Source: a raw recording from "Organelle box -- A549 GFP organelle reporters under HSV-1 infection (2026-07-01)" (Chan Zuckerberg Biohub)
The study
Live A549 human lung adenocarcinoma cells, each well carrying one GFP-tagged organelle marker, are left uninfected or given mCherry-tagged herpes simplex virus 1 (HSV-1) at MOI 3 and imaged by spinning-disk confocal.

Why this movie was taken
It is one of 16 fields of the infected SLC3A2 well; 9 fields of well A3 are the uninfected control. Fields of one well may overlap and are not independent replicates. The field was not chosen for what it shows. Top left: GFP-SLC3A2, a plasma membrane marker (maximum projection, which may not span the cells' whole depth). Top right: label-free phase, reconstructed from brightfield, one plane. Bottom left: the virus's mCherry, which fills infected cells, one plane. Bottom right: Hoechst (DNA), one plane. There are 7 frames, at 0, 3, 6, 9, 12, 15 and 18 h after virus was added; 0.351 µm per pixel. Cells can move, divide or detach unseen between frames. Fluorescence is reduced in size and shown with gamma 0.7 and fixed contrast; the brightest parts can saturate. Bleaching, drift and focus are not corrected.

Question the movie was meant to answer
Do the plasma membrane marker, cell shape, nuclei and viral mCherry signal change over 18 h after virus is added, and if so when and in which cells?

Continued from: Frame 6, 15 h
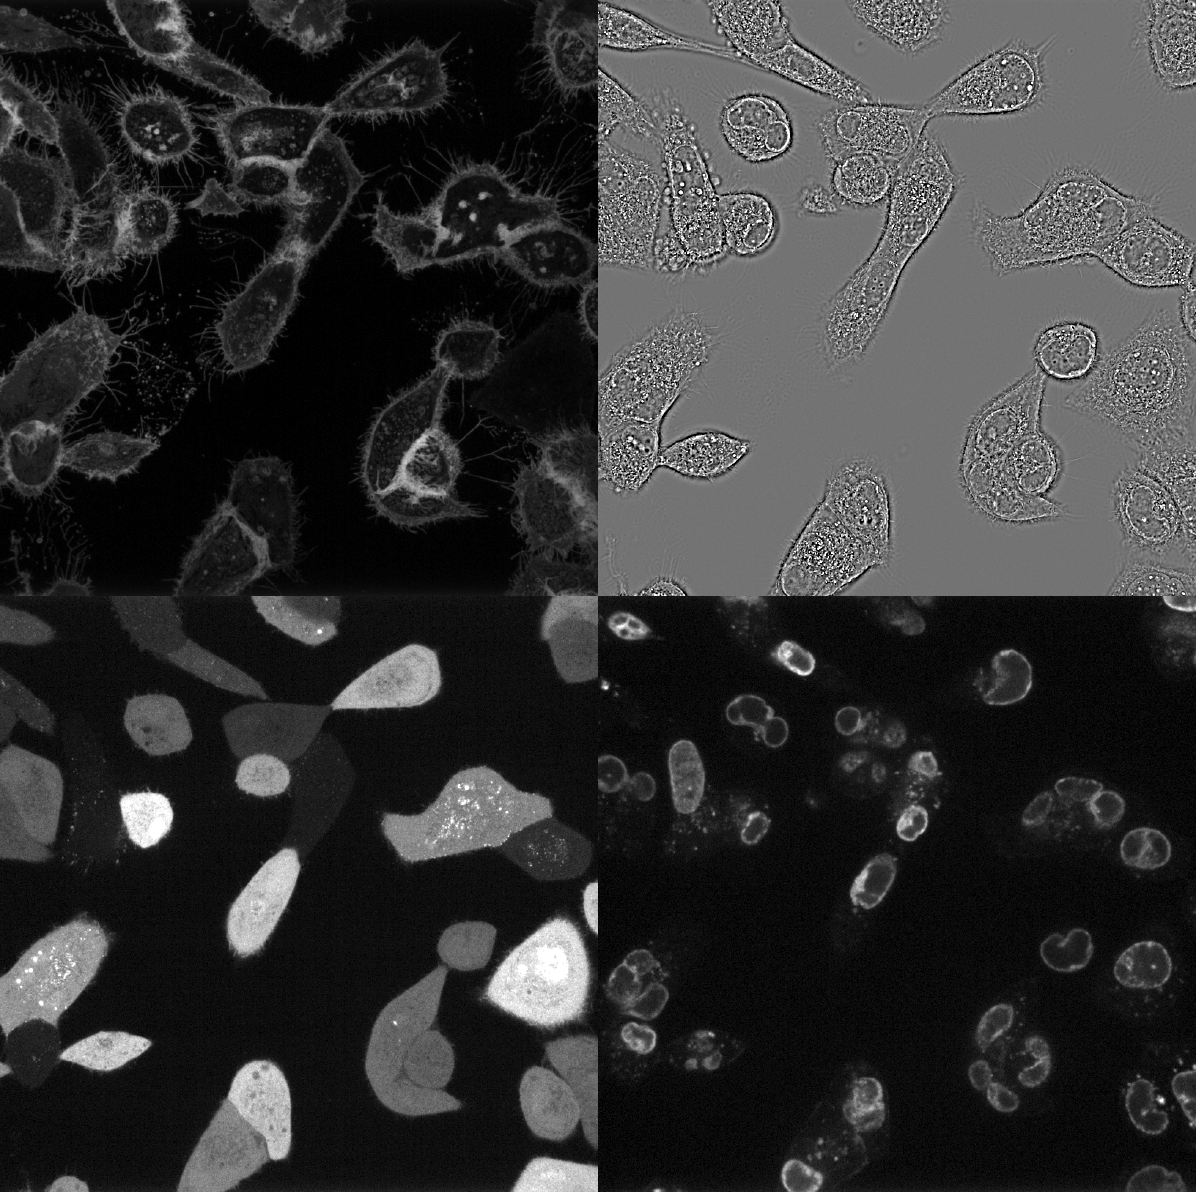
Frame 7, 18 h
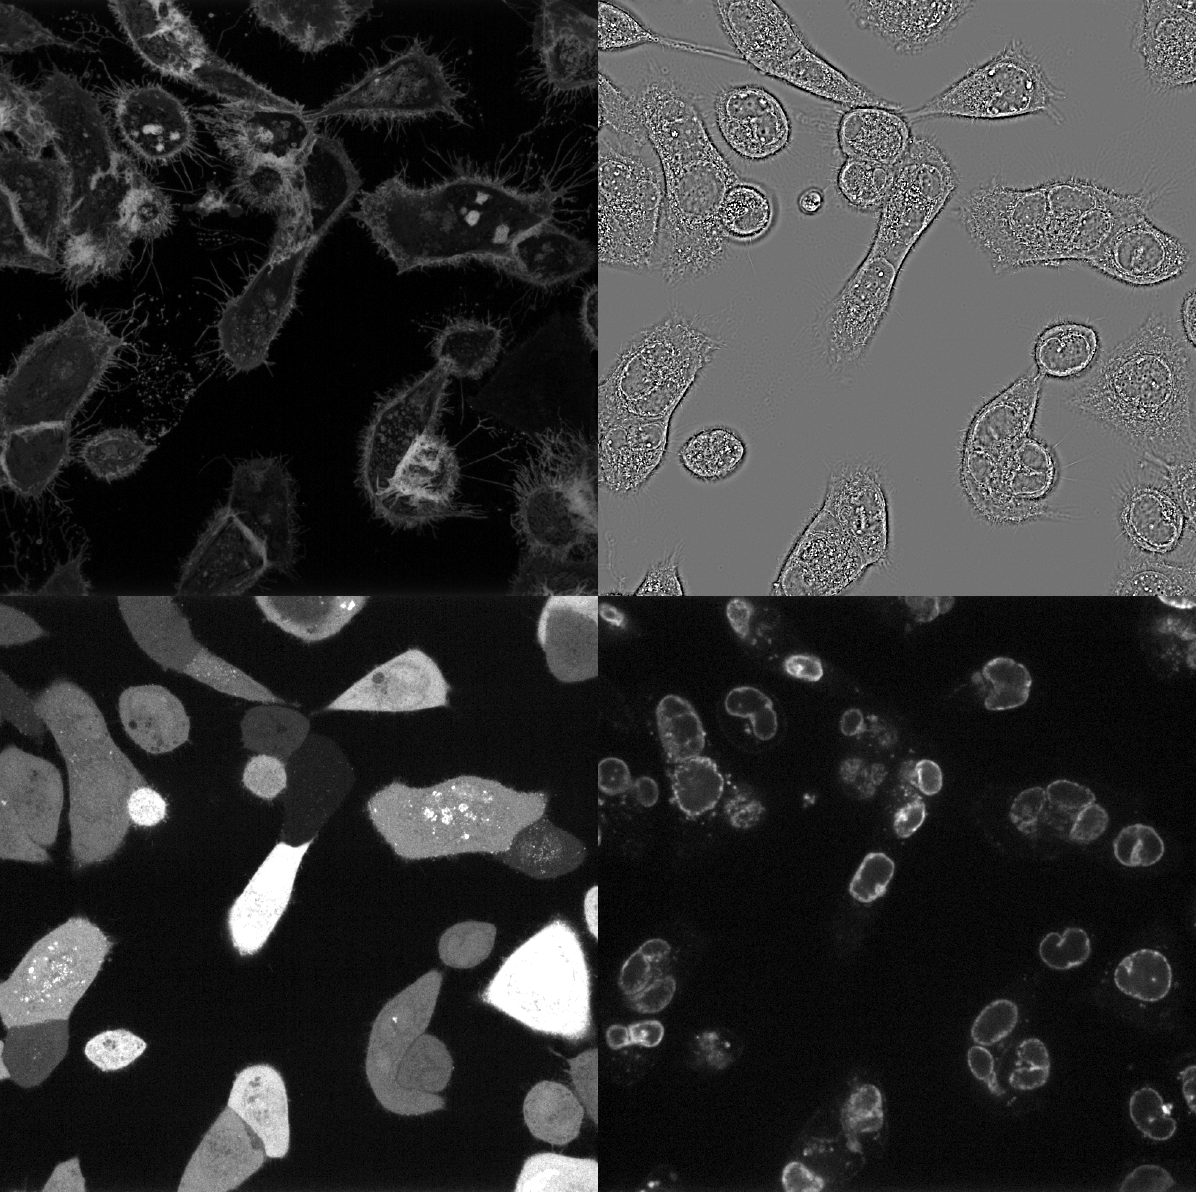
Viral expression is still climbing as the series ends, most strikingly in the large upper-left cell that held only a trace of mCherry at 15 h. It has flattened, fills evenly with moderate mCherry and shows two nuclei, both with rim-weighted Hoechst. The extra nucleus suggests fusion with an infected cell. The leader missing since 12 h is one candidate donor, since its hollow nucleus was of similar size; the bright round neighbour remains distinct, though smaller. The speed of the rise does not decide it, because the lower spindle brightened at least as steeply between 9 and 12 h without visible fusion. Expression of the cell's own virus, with a second nucleus moving into view, is equally possible.

In the right-hand syncytium, three nuclei pack together while SLC3A2 spots and mCherry puncta consolidate into fewer, larger central bodies, probably by endosome or lysosome merging. The crescent's SLC3A2 partition has become a dense mesh, yet a shallow mCherry step persists, arguing against full mixing with the wrapped cell.

The lower spindle and large right-hand cell now largely saturate, so their plateau is unreadable. The central binucleate cell stays faint. The lower-left spindle has rounded and left its neighbour. Cells thus differ greatly at 18 h, and widespread lysis is not evident.

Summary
HSV-1 delivers its genome to the nucleus, where viral genes are read and viral DNA copied, while viral proteins remodel the cell's cortex, contacts and surface. At 0 h A549 cells form flat islands with SLC3A2-lined junctions and no mCherry. By 3 h contacts loosen and margins retract; by 6 h many cells are spindles or spheres trailing fibres, and SLC3A2-marked area falls from about 69% of the field at 0 h to 50% at 6 h and 41% by 12 h. Viral expression becomes clear in a few cells at 6 h, reaches about half the cell area by 9 h and nearly all visible cells by 18 h, at very different levels. Host chromatin moves to the nuclear rim from 6 h in the leading cells and in most nuclei by 12–18 h, consistent with expanding replication compartments (PMC6832731). Two lower-right cells probably fuse between 6 and 9 h, and a right-hand pair very probably between 9 and 12 h; the pair's contact SLC3A2 collapses, then becomes internal bodies by 15–18 h. Rounding is partly reversible: some cells respread while infection advances. Most cells are still attached at 18 h.

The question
Yes for this field, with limits on cause. All four readouts change. Shape and junctional SLC3A2 change first, across most cells (0 to 6 h). Total SLC3A2 signal falls early too, by nearly half by 6 h and by over 60% by 18 h. mCherry and chromatin displacement appear together in the leaders at 6 h, then in most cells (9 to 18 h). Probable fusion (from 6 to 9 h) and enlarging internal SLC3A2 bodies (12 to 18 h) come later. In three uninfected fields imaged alike, cells spread and divide until they cover about 90% of the field, SLC3A2 signal rises, mCherry stays at background and hollow nuclei do not become common. Light stress and bleaching therefore do not explain the contraction or dimming, although membrane of rounded cells may lie above the projected depth. The nuclear change, tracking mCherry in the leaders, is most convincingly viral. Early contraction precedes clear reporter and is probably viral, but one infected and one uninfected well cannot exclude a well effect. Three-hour gaps leave onset times and some cell identities uncertain, and one field is not a replicate.

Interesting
1. Neighbours differ in outcome: the right-hand pair and the two cells forming the lower-right crescent probably fused, yet the crescent wraps a third cell for at least 9 h without fully mixing. The wrapped cell's mCherry rises from about half to about three quarters of the crescent's, then holds. This may be a partial cell-in-cell structure, or contact lacking enough fusion glycoprotein. Fairly sure of the difference, unsure of the cause. Test with z-stacks, surface gB/gD staining and gB-null virus.

2. Reporter level and chromatin stage can separate. The central binucleate cell stays faint at 18 h, although its nuclei have become rim-weighted. Fusion may have diluted mCherry, or viral replication may exceed reporter output; the right-hand syncytium, by contrast, doubled its mean mCherry while fusing. Moderately sure. Test by staining ICP8 and viral DNA, and by mixing differently labelled cells.

3. SLC3A2 bodies enlarge inside the syncytium near bright mCherry puncta, and also inside the upper-left round cell, which lacks such puncta. Contact membrane may be internalised, but fusion may not be required. Bright SLC3A2 patches also occur in some cells at 0 to 3 h and in an uninfected cell, so such bodies alone are not specific to infection. Moderately sure of internalisation; single-plane mCherry limits colocalisation. Test with LAMP1 staining, surface-labelled SLC3A2 and endocytosis inhibitors.

